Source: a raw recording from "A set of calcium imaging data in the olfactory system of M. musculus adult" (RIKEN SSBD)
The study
In vivo two-photon GCaMP imaging of the adult mouse olfactory system (sensory neurons, their axon terminals in glomeruli, and mitral/tufted cells), made to compare activity during nasal airflow (natural breathing, artificial sniffing or continuous flow) and during odors at several dilutions.

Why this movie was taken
It is one trial of a benzaldehyde/valeraldehyde series under periodic or continuous airflow; at least one other trial has the same caption. Here the labels imply valeraldehyde 1:100 with continuous airflow instead of sniff pulses; the odor itself may be pulsed. The signal is from mitral/tufted cells, inferred to be dendrites in glomeruli; GCaMP (variant not recorded) brightens when calcium rises. Both panels show the same 509 x 24 µm strip, 0.66 µm per pixel, enlarged 3x. Top: gray fluorescence, fixed contrast, lightly smoothed. Bottom: dF/F against the 47-52 s mean, 4 µm blur: black no change, red +30%, yellow +80%, white +150% or more, blue -25%, cyan -50%. 207 frames, 0.106 s apart, each the mean of 3 scans, cover 47.0-68.8 s of a 76 s recording. Stimulus times are not recorded; odor onset near 54 s is inferred from sampled trials of the series. There is no motion or bleaching correction, so tissue shifts or fading can also change dF/F.

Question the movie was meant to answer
Does fluorescence along the strip change around the inferred odor time under continuous airflow, and if so where, in which direction and with what time course?

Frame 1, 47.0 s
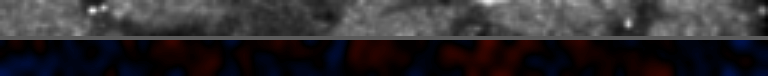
The strip probably crosses several glomeruli of the olfactory bulb, where the apical dendrites of mitral and tufted cells branch into tufts. Patches of brighter, fine-grained neuropil that fit such tufts alternate with darker gaps, which may be periglomerular cell bodies, vessels or unlabelled tissue. From other work, each glomerulus collects axons from sensory neurons expressing one odorant receptor. Their glutamate, partly relayed by external tufted cells, depolarizes the tufts, and calcium enters through NMDA receptors and voltage-gated channels. Periglomerular and short-axon cells inhibit the same circuit, so an odor can excite some glomeruli and suppress others.

Many sensory neurons also respond to airflow itself, so sniffing normally imposes a rhythm on these cells. Continuous flow should remove that pulsing while leaving a steady mechanical drive, on which valeraldehyde is then tested.

The dendrites are now in their resting state, about 7 s before the inferred odor onset. GCaMP sits close to its baseline mean, slightly above it in several tuft regions toward the middle of the strip and slightly below it elsewhere. These weak deviations could be spontaneous or airflow-driven activity, but scan noise or slight tissue movement would look similar, and one frame cannot separate them.

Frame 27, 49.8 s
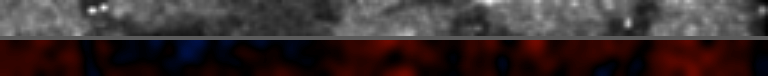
The tufts stay in their resting regime, with small, reversing calcium fluctuations and no sustained response, as expected before the inferred odor onset. Whole patches of neuropil rise or fall together, and their limits often match the darker gaps between tufts. Around 48.0 s the tuft at one end dips while the one at the opposite end rises; by 48.4 s the latter has fallen below baseline. By 49.8 s most tufts are weakly positive together, while the dimmer stretch between the first tufts stays mixed.

This grouping fits spontaneous activity shared within each glomerulus. In other work, mitral and tufted cells of one glomerulus are coupled by gap junctions, dendritic glutamate release and external tufted cells, so their calcium can fluctuate together. It makes independent pixel noise a weaker explanation. The landmarks hold position, arguing against large lateral movement, but slight focal shifts remain possible. A steady airflow drive cannot be read from dF/F, since it would be part of the baseline.

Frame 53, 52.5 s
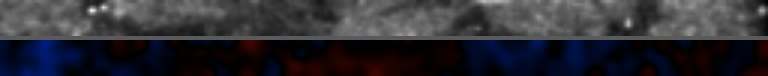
The tufts remain in their resting regime, and calcium keeps rising and falling by small amounts without a lasting response. After the shared weak rise at 49.8 s, the tuft at the end beside the paired bright spots falls below baseline by 50.2 s while the tuft at the opposite end stays raised. By 50.7 s nearly the whole strip is slightly low.

Neighbouring tufts then diverge. The one between the two dark gaps in the far half is raised at 52.1 s and mostly low at 52.5 s, while the tuft just before it stays weakly positive. A single global cause, such as focal drift or laser change, explains this poorly, though it could contribute to the shared dip. More likely, each glomerulus has its own spontaneous bursts and inhibition, plus some common input. Reversal within half a second suggests brief bursts with fast calcium clearance, although noise contributes at this amplitude. No stepwise fading appears, and nothing yet resembles an odor response.

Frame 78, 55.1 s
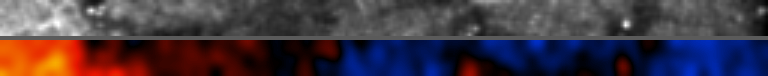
The glomerulus at the end beside the paired bright spots now responds strongly, probably to valeraldehyde. Its mitral/tufted dendrites only flickered around baseline through 55.0 s, then calcium rose within about 0.1 s to roughly +40-60%, far beyond earlier fluctuations. The rise fills the tuft and drops sharply at the dark gap, as expected if sensory axons sharing one receptor drive it, with external tufted cells and dendritic glutamate probably amplifying the input.

The next tuft is weakly raised, perhaps from lower odor affinity or scattered and out-of-focus light. The middle tuft and the far half sit about 5-13% below baseline. This dip began at 54.9 s, before the end tuft rose, so inhibition triggered by that tuft's response cannot have started it. The tissue begins to slip along the strip at the same time, by about 1 µm so far, and may contribute. But similar dips precede the odor rise in a repeat trial and in benzaldehyde trials under continuous flow, so a brief loss of airflow drive as the odor valve switches is a plausible guess, as is inhibition from glomeruli outside the strip.

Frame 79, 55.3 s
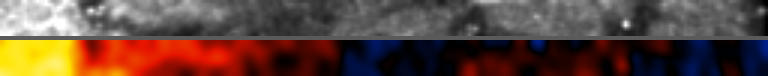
Valeraldehyde now appears to recruit a second group of mitral/tufted dendrites while the first response keeps growing. In about 0.1 s, the end tuft climbs from roughly +50% to +80-90% throughout its neuropil, so calcium is still entering faster than it is cleared. The neighbouring tuft beyond the dark gap goes from about +10% to about +30%, and the dimmer stretch after it reaches only about +10%.

The neighbour's signal grows proportionally much more than the end tuft's, so scattered light alone, which should scale with its source, explains it poorly. A later, weaker response fits sensory axons with lower affinity for the odor, or slower excitation through local circuits; these frames cannot tell which.

The middle tuft and far half have largely returned to baseline, with weak patches of both signs, so their dip lasted only about 0.3 s. The tissue has not moved back: it has slipped slightly further, to about 1.4 µm. Sideways displacement therefore explains the dip poorly. A brief loss of airflow-driven input, or a short inhibitory episode, fits better, although a passing focal change is not excluded.

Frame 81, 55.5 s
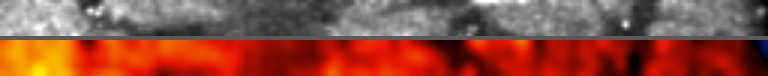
Excitation now spreads to every tuft in the strip while the first responder begins to decline. The middle tuft and both tufts of the far half go from near baseline to about +10-20% by 55.4 s and +20-30% by 55.5 s, with the middle tuft starting last and rising most. The neighbouring tuft peaks near +40% at 55.4 s, while the end tuft holds near +85% at 55.4 s and then drops to roughly +60%.

This order fits odor building up in the nose and recruiting lower-affinity receptors later, probably with some spread through local circuits. The early decline may reflect feedback inhibition, sensory adaptation or simply calcium clearance.

A bright structure at the strip's edge dims during the earlier dip and brightens together with these tufts, so it may be an active process or cell. The tissue keeps slipping, now by about 1.7 µm, but neighbouring tufts rise together over two steps and the dark gaps change less, so calcium entry explains the main increase better than movement.

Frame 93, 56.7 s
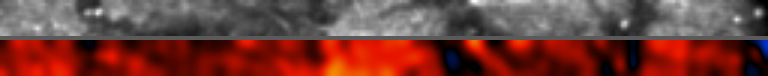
Valeraldehyde now appears to drive the end glomerulus in repeated bursts. Its mitral/tufted dendrites rebound to about +95% by 55.9 s, fall to roughly +40% by 56.1 s, climb to about +85% by 56.4 s and drop to +25% at 56.7 s. The decline at 55.5 s was therefore a trough between bursts, not lasting adaptation.

Peaks roughly 0.6 s apart match the artificial-sniff interval used in the periodic-airflow trials, yet these dendrites showed no such cycle before the odor. An odor delivered in pulses is therefore likelier than a steady breathing or flow rhythm, though alternating local excitation and inhibition is not excluded. In other work, mitral and tufted cells follow odor pulses at 2 Hz and faster (PMC9145232). The neighbouring tuft fluctuates more weakly and fades to about +15%. The middle tuft stays at +30-45% and is strongest at 56.1 s, while the end tuft is low, so the glomeruli do not share one time course. The far half falls from about +25-30% to +15-20%.

The tissue has slipped by nearly 3 µm, bringing a thin, probably dendritic, process into view and turning some gaps negative. This slow drift can alter fixed patches but not produce the bursts.

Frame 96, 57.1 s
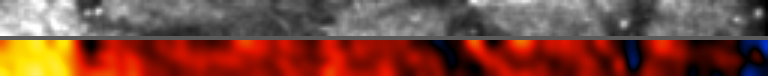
The end glomerulus fires another burst on the same roughly 0.6 s rhythm. Its mitral/tufted dendrites rise to about +35% by 56.8 s, jump to about +65-70% by 56.9 s and reach about +75-80% at 57.1 s. With peaks near 55.3, 55.9 and 56.4 s and this rise, a regular external drive such as pulsed odor is more likely than irregular local bursting, though an intrinsic rhythm is not excluded. The peak is lower than the +95% at 55.9 s, and the trough before it was also lower, so a steady part of the response is probably fading while each volley still adds about as much calcium.

As this tuft rises, the middle tuft falls from about +30% to +20%, and the last tuft of the far half from about +20% to +10%. The middle tuft was also strongest when the end tuft was low at 56.1 s, so the two may respond at different phases of one cycle, through slower input or lateral inhibition. The neighbouring tuft rises only modestly, mainly beside the gap. The tissue drifts slowly and without a matching rhythm, so movement explains these opposite changes poorly.

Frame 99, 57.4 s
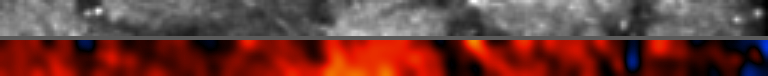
The end glomerulus has finished its burst, and the middle glomerulus takes over about 0.2 s later. The end tuft's mitral/tufted dendrites peaked near 57.1 s and then fell steadily through about +65% and +35% to +10-15%, while the middle tuft climbed from about +20% to +40% by 57.3 s and held. The middle tuft was also high at 55.5 and 56.1 s, each time about 0.2 s after an end-tuft peak, which supports a fixed delay within one shared cycle. Later spiking of its sensory neurons, perhaps from lower odor affinity, would explain this; release from lateral inhibition as the end tuft falls quiet is also possible.

The end tuft's fast fall implies that calcium entry stops almost completely between bursts, probably helped by periglomerular inhibition. Its troughs have deepened, from about +40% to +25% and now lower, so any sustained component may be weakening. The neighbouring tuft fades modestly and the far half barely changes. Landmarks stay steady, so movement is an unlikely cause.

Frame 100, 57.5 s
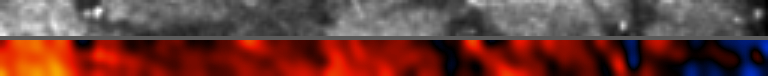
The end glomerulus starts its next burst on schedule. Its mitral/tufted dendrites jump from about +15-20% to +45% in a single 0.1 s step, about 0.6 s after the equally abrupt jump at 56.9 s. The rise fills the tuft together and stops at the dark gap, so its sensory axons probably fire a synchronous volley that local excitation may amplify. The deep trough at 57.4 s therefore did not mean the glomerulus was losing its response, and the regular onset again favours an external cyclic drive.

As this tuft rises, the middle tuft falls from about +33% to +20%, repeating their alternation at 57.1 s. The neighbouring tuft changes little.

The last tuft of the far half falls from nearly +10% to about baseline, with patches below it, as it also fell during the previous burst's rise. The tissue drifts slowly without a matching cycle, so breathing-linked movement explains this poorly. The tuft probably carries a weak, delayed excitation of its own that decays at this phase; inhibition locked to the cycle could add to the fall.

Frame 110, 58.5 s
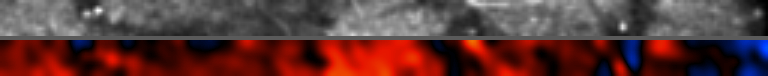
The end glomerulus runs through two more complete bursts, keeping the roughly 0.5-0.6 s rhythm. Its mitral/tufted dendrites reach about +70% by 57.7 s, fall to +20% at 58.0 s, return to +70% at 58.2 s and drop to +15% at 58.5 s. Calcium almost clears in each trough and each swing is still about 50 percentage points, so sensory input probably arrives as repeated volleys of nearly constant strength. The peaks are lower than the first ones, but so are the troughs, which fits a fading sustained component more than weakening volleys.

The middle tuft swings between about +16-25% and peaks of +30-35% at 57.8 and 58.4 s. Its 57.8 s rise comes while the end tuft is still around +45%, so release from that tuft's inhibition explains it less well than later or slower sensory input.

The neighbouring tuft weakly follows the end tuft, about 0.1 s later, which fits weak shared drive or some scattered light. The last far tuft climbs from about baseline at 57.6 s to +10% at 57.8-57.9 s, falls to about +3% and rises again to +9% at 58.3 s, a small cycle of its own. The tissue is still slipping slowly, without this rhythm.

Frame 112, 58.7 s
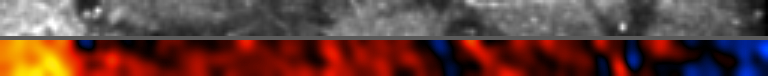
The end glomerulus begins another burst, about 0.5 s after its 58.2 s peak, so the rhythm continues. Its mitral/tufted dendrites rise from about +15% to +30% by 58.6 s and +60% by 58.7 s, across the whole tuft and up to the dark gap. Calcium entry is still accelerating, as a synchronous sensory volley with local glutamatergic amplification could produce. The near-complete trough at 58.5 s again did not weaken the next response.

The middle tuft does the opposite, falling from about +30% to +16%, as low as at 57.6 s. Later volleys followed by calcium clearance could explain the alternation; lateral inhibition from the end glomerulus could add to the fall, but timing alone cannot show this.

The neighbouring tuft barely follows this rise so far, arguing against strong light spillover. Negative patches near the far end persist and fit the tissue's slow slip, now about 4 µm. On top of them, the last far tuft again sinks by a few percent to baseline as the end tuft rises, a small dip that is locked to the cycle and fits decay of its own delayed excitation, or inhibition.

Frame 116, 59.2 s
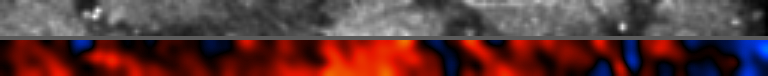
The end glomerulus completes this burst, and the middle glomerulus again follows about 0.2 s later. The end tuft's mitral/tufted dendrites peak at about +70% at 58.9 s, then fall through about +55% and +25% to around +12% by 59.2 s. The middle tuft climbs from about +16% to +31% by 59.0 s and +33% at 59.1 s, weaker than its early peak of about +45% at 56.1 s. Most of that climb comes while the end tuft is still well above baseline, so later sensory input explains the delay better than release from lateral inhibition.

The end tuft loses about half its signal every 0.1-0.15 s, so calcium entry must stop abruptly and the indicator is probably a fast variant; GCaMP6f decays in about 0.15 s (PMC7378796). Seven peaks from 55.3 to 58.9 s average 0.6 s apart, which favours an external pacemaker. Peaks have fallen from about +95% to +70% and troughs by a similar amount, so a sustained response fades while the volleys themselves change little.

The neighbouring tuft changes little beyond a modest rise beside the gap. The last far tuft briefly rises to about +8% just after the end tuft's peak. The slow tissue drift is an unlikely cause of these cycles.

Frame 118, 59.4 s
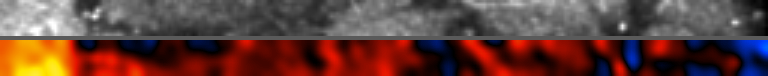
The end glomerulus launches another burst, about 0.6 s after the last onset. Calcium in its mitral/tufted dendrites climbs from about +12% to +35% at 59.3 s and +60% now. The outermost part rises at the same time but reaches only about +50%, so its dendrites probably receive the same volley with weaker input, or more unresponsive neuropil dilutes their signal there. The rise still ends at the dark gap.

The middle tuft falls from about +31% to +24% and then +17%, more slowly than the end tuft clears. Its longer plateaus therefore probably reflect calcium entry that is prolonged, or spread in time across its axons. The fall is already under way as the end tuft starts to rise, so the end of its own sensory drive is a sufficient explanation, although fast lateral inhibition remains possible.

The neighbouring tuft brightens only in patches. The last far tuft has dropped from about +8% at 59.1 s to baseline at 59.3 s, the same small dip it shows at other onsets. It may be the falling phase of a weak, delayed response, and some cycle-locked inhibition is not excluded.

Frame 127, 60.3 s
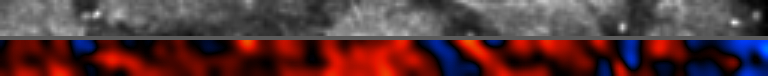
The end glomerulus runs another full cycle and most of the next, still about 0.5-0.6 s apart. Calcium in its mitral/tufted dendrites peaks near +65% at 59.5 s, falls to about +20% by 59.7 s, returns to +65-70% at 60.0 s and is mostly gone by 60.3 s, at about +10%. The bursts stay strong while the floor stays low, so the odor response here is now largely phasic, with little sustained calcium entry between volleys.

The middle glomerulus keeps a later phase, now nearer 0.3 s behind: about +26% at 59.7-59.8 s, +13% at 60.0 s and +23% at 60.3 s. Two more repeats strengthen the case for locked timing, probably set by later sensory input; inhibition between the glomeruli is not excluded. Its peaks have fallen by almost half since 56.1 s, so its response is fading more than the end tuft's volleys.

The last far tuft returns to baseline at 59.9-60.0 s, during the new rise, and recovers slightly after it. This small dip recurs with the cycle, whereas the tissue drift does not, so decaying excitation or inhibition explains it better than breathing-linked movement.

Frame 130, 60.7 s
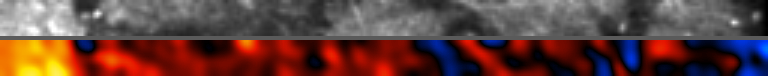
The end glomerulus fires its next burst about 0.6 s after the previous one, so the deep trough at 60.3 s did not signal a failing odor response. Calcium in its mitral/tufted dendrites starts up from about +10% to +20% at 60.4 s, jumps to +50% a tenth of a second later, and slows to about +60-65% now. Most calcium entry is thus packed into roughly 0.1-0.2 s, as expected of a synchronized sensory volley, probably boosted by dendritic glutamate and external tufted cells. The outermost neuropil again rises in step but less strongly.

The middle glomerulus declines over the same interval, from about +23% to +15%, keeping its later phase. Its fall is gradual, with no sharp drop at the end tuft's jump, so fading sensory drive still suffices without lateral inhibition.

The neighbouring tuft gains only about 10 percentage points. Negative patches around the far tufts persist through the burst and fit the lasting tissue shift, now about 5-6 µm; the tuft itself stays within a few percent of baseline.

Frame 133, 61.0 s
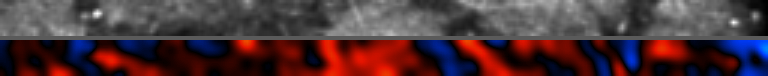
The end glomerulus shuts off its burst completely, and the middle glomerulus takes its turn late in that fall. Calcium in the end tuft's mitral/tufted dendrites drops from about +65% to +48%, +22% and then near baseline within 0.3 s, with some neuropil slightly below it. The steps do not shrink as simple exponential clearance would predict, so calcium entry probably tapers before stopping. Active inhibition may then silence even the resting activity included in the baseline, but slight fading or a focal shift could also lower the trough.

The middle tuft stays near +15% until 60.9 s and reaches only about +20% at 61.0 s. Unlike at 59.0 s, it climbs mainly once the end tuft is almost quiet, so release from inhibition is somewhat more plausible here, though late sensory input still fits.

The neighbouring tuft fades with the end tuft, partly below baseline, consistent with weak shared drive. The last far tuft instead rises from about +4% to +10% by 60.9 s before easing, a small, delayed response to the same cycle. The tissue drift has nearly stopped.

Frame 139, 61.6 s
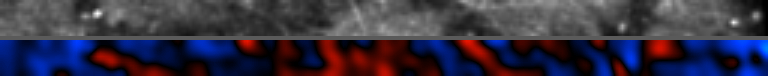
The end glomerulus misses its next burst and goes quiet, so the valeraldehyde drive, probably together with the pulses pacing it, has just ended. A new rise was due near 61.1 s. Instead, calcium in the end tuft's mitral/tufted dendrites keeps falling, to about -10 to -15% by 61.2 s and -20% or lower in places at 61.3 s, then recovers slightly to about -10 to -15%. Undershooting the baseline suggests that resting activity is suppressed, perhaps by lingering periglomerular inhibition, after-hyperpolarization or loss of airflow-driven input. Bleaching or the earlier tissue shift may add an offset, but the partial recovery and the now steady landmarks argue against either as the whole cause.

The middle tuft peaks at only about +20% at 61.2 s, half a second after the end tuft's last peak, and eases to about +7% by 61.6 s. Its excitation probably decays slowly without a new cycle to cut it short, though its fixed patches suggest that part of the remainder is tissue shift. The dim stretch also declines slowly. The neighbouring tuft and parts of the far half sink slightly below baseline, consistent with a general loss of drive.

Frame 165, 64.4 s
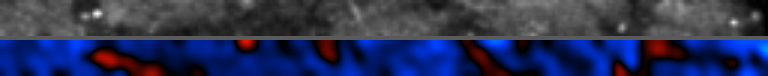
The mitral/tufted dendrites have left the odor response and returned to low, irregular activity. The end glomerulus fires no burst through 64.4 s and its former 0.6 s cycle is absent, so the regular drive has stopped after about 6 s. Since the rhythm appeared and vanished with the odor response, pulsed odor is a likelier source than a steady flow or breathing cycle.

The end tuft recovers to about baseline, slightly above it in places, at 62.0-62.3 s, then drifts to about -14% by 63.0 s and -19% at 63.9 s before partly recovering. The middle tuft loses its residual excitation by about 62.0 s and later sinks to about -10%. The tuft between the two dark gaps returns to baseline at 63.0 s and falls again, which fits resumed spontaneous activity.

Most tufts now sit below baseline. Tissue shift, by about 6 µm in total, and some bleaching probably contribute, and positive patches that stay fixed beside landmarks fit this. They are unlikely to explain the end tuft fully: benzaldehyde trials under the same flow, one of which I can confirm drifted comparably, leave it only about 3-5% low, whereas other valeraldehyde trials leave it 10-13% low. Reduced resting activity after a strong response is therefore likely, by inhibition or sensory fatigue.

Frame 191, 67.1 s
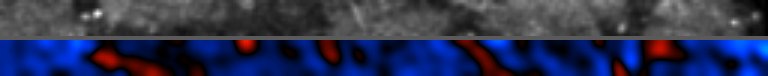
The mitral/tufted dendrites stay in their post-odor state, with calcium mostly slightly below baseline and only brief, weak local rises. The end glomerulus fires no burst at any moment sampled, and just eases toward baseline at 65.3 and 66.7 s, so the valeraldehyde drive has not returned.

Part of the middle tuft rises to about +10% at 64.8 s and slightly more at 65.7 s, is low between, and sinks again by 66.7 s. The neighbouring tuft and the one between the two dark gaps are instead highest near 66.2 s. These separate time courses fit spontaneous bursts in individual glomeruli, as before the odor. The middle and end tufts again tend to differ in sign, perhaps a trace of airflow-locked input, but the changes are too small and sparsely sampled to tell.

The strip at 67.1 s nearly matches 64.4 s, so ongoing bleaching is a poor explanation for the offset. A lasting slight tissue shift or lower resting activity fits better.

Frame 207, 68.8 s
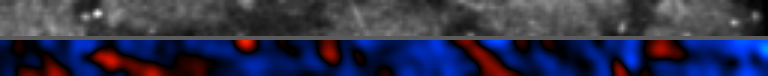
The mitral/tufted dendrites stay in their post-odor state to the end of the movie, with weak fluctuations and no burst. Calcium in the end tuft stands near -10% at 67.6 and 68.3 s, sinks to about -15 to -18% at 68.0 s and -14% at 68.5 s, and finishes near baseline, up to about +10-15% beside the gap. These swings show no 0.6 s cycle, so they are probably spontaneous and not a residue of a breathing or flow rhythm. The middle tuft is partly raised at 68.0 s, when the end tuft is low, yet both are low at 68.5 s, which weakens the earlier suggestion of opposite phases persisting after the odor.

The end tuft's recovery argues against bleaching or lost responsiveness there. Positive patches fixed beside landmarks still fit the lasting tissue shift. Overall, the odor period evoked about 6 s of rhythmic excitation, strongest in the end glomerulus and delayed in the middle one, on top of a slowly fading rise across the strip. Because the rhythm is confined to that period, it fits pulsed odor under continuous flow.

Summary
The strip probably crosses several glomeruli, where sensory axons excite mitral/tufted dendrites and local interneurons inhibit the circuit. From 47.0 to 54.8 s, dendritic calcium fluctuated weakly, together within each tuft and almost independently between tufts, as expected of spontaneous activity. At 54.9-55.2 s the middle tuft and far half dipped by about 5-13%; the end glomerulus then responded strongly, probably to valeraldehyde, and by 55.5 s every tuft was raised. The end tuft fired ten peaks about 0.6 s apart, from 55.3 to 60.7 s. Peaks fell from about +95% to +65% and troughs from about +48% to +12%, so the swing stayed near 50-60 percentage points: volleys of sensory input probably continued while a sustained component faded. The middle tuft lagged by about 0.2-0.3 s and its peaks declined from about +45% to +20%. The neighbouring tuft followed the end tuft weakly, and the far half, raised to about +25-30% at first, faded with only a small ripple. The burst due near 61.1 s never came. Activity then stayed low and irregular to 68.8 s, mostly slightly below baseline, through reduced resting activity, tissue shift, or both.

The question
Partly. Fluorescence clearly changes near the inferred odor time: compare 47.0 s with 55.5 s. The main change is a rise across the strip, strongest in the end glomerulus, later in the middle one and weaker elsewhere. It lasts about 6 s and combines a fading sustained part with a rhythm; 58.5 s (middle high, end low) and 60.7 s (end high, middle low) show the two phases. Decreases, just before onset and afterwards, are small. The tissue slips by about 6 µm between 54.8 and 61 s, which can distort fixed patches and the later baseline, but this drift has no 0.6 s cycle. The movie cannot prove that valeraldehyde caused the response, or what paced it, because stimulus and breathing times are missing; a repeat trial with the same caption shows the same pattern.

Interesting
1. The end glomerulus bursts at about 1.7 Hz only while the odor response lasts. Periodic-airflow trials show the same period throughout, before and after odor too, whereas here it is absent outside the response. Pulsed odor under continuous flow is the likeliest pacemaker; flow pulsed only with the odor, or an intrinsic rhythm, is less likely but possible. Recording odor concentration, nasal pressure and respiration would settle it.

2. The middle glomerulus repeatedly peaks about 0.25 s after the end one. The delay recurs in the repeat trial but is only about 0.05 s for benzaldehyde under continuous flow, so it depends on the odor and is not a fixed wiring delay. Glomeruli may encode odor by phase, through later sensory input or lateral inhibition. Imaging sensory terminals in the same glomeruli, varying concentration and locally blocking GABA receptors would test this.

3. Calcium falls below baseline when bursting stops. In the end tuft the later offset is about 10-13% in the valeraldehyde trials, with either airflow, but only about 3-5% after benzaldehyde under continuous flow, so suppressed resting activity is likely, beyond tissue shift or bleaching. The small dip before onset, also seen in other continuous-flow trials, begins before the end tuft responds and may be a brief loss of airflow drive. Motion correction, a calcium-insensitive red marker, valve-switch trials without odor and GABA receptor block would help.

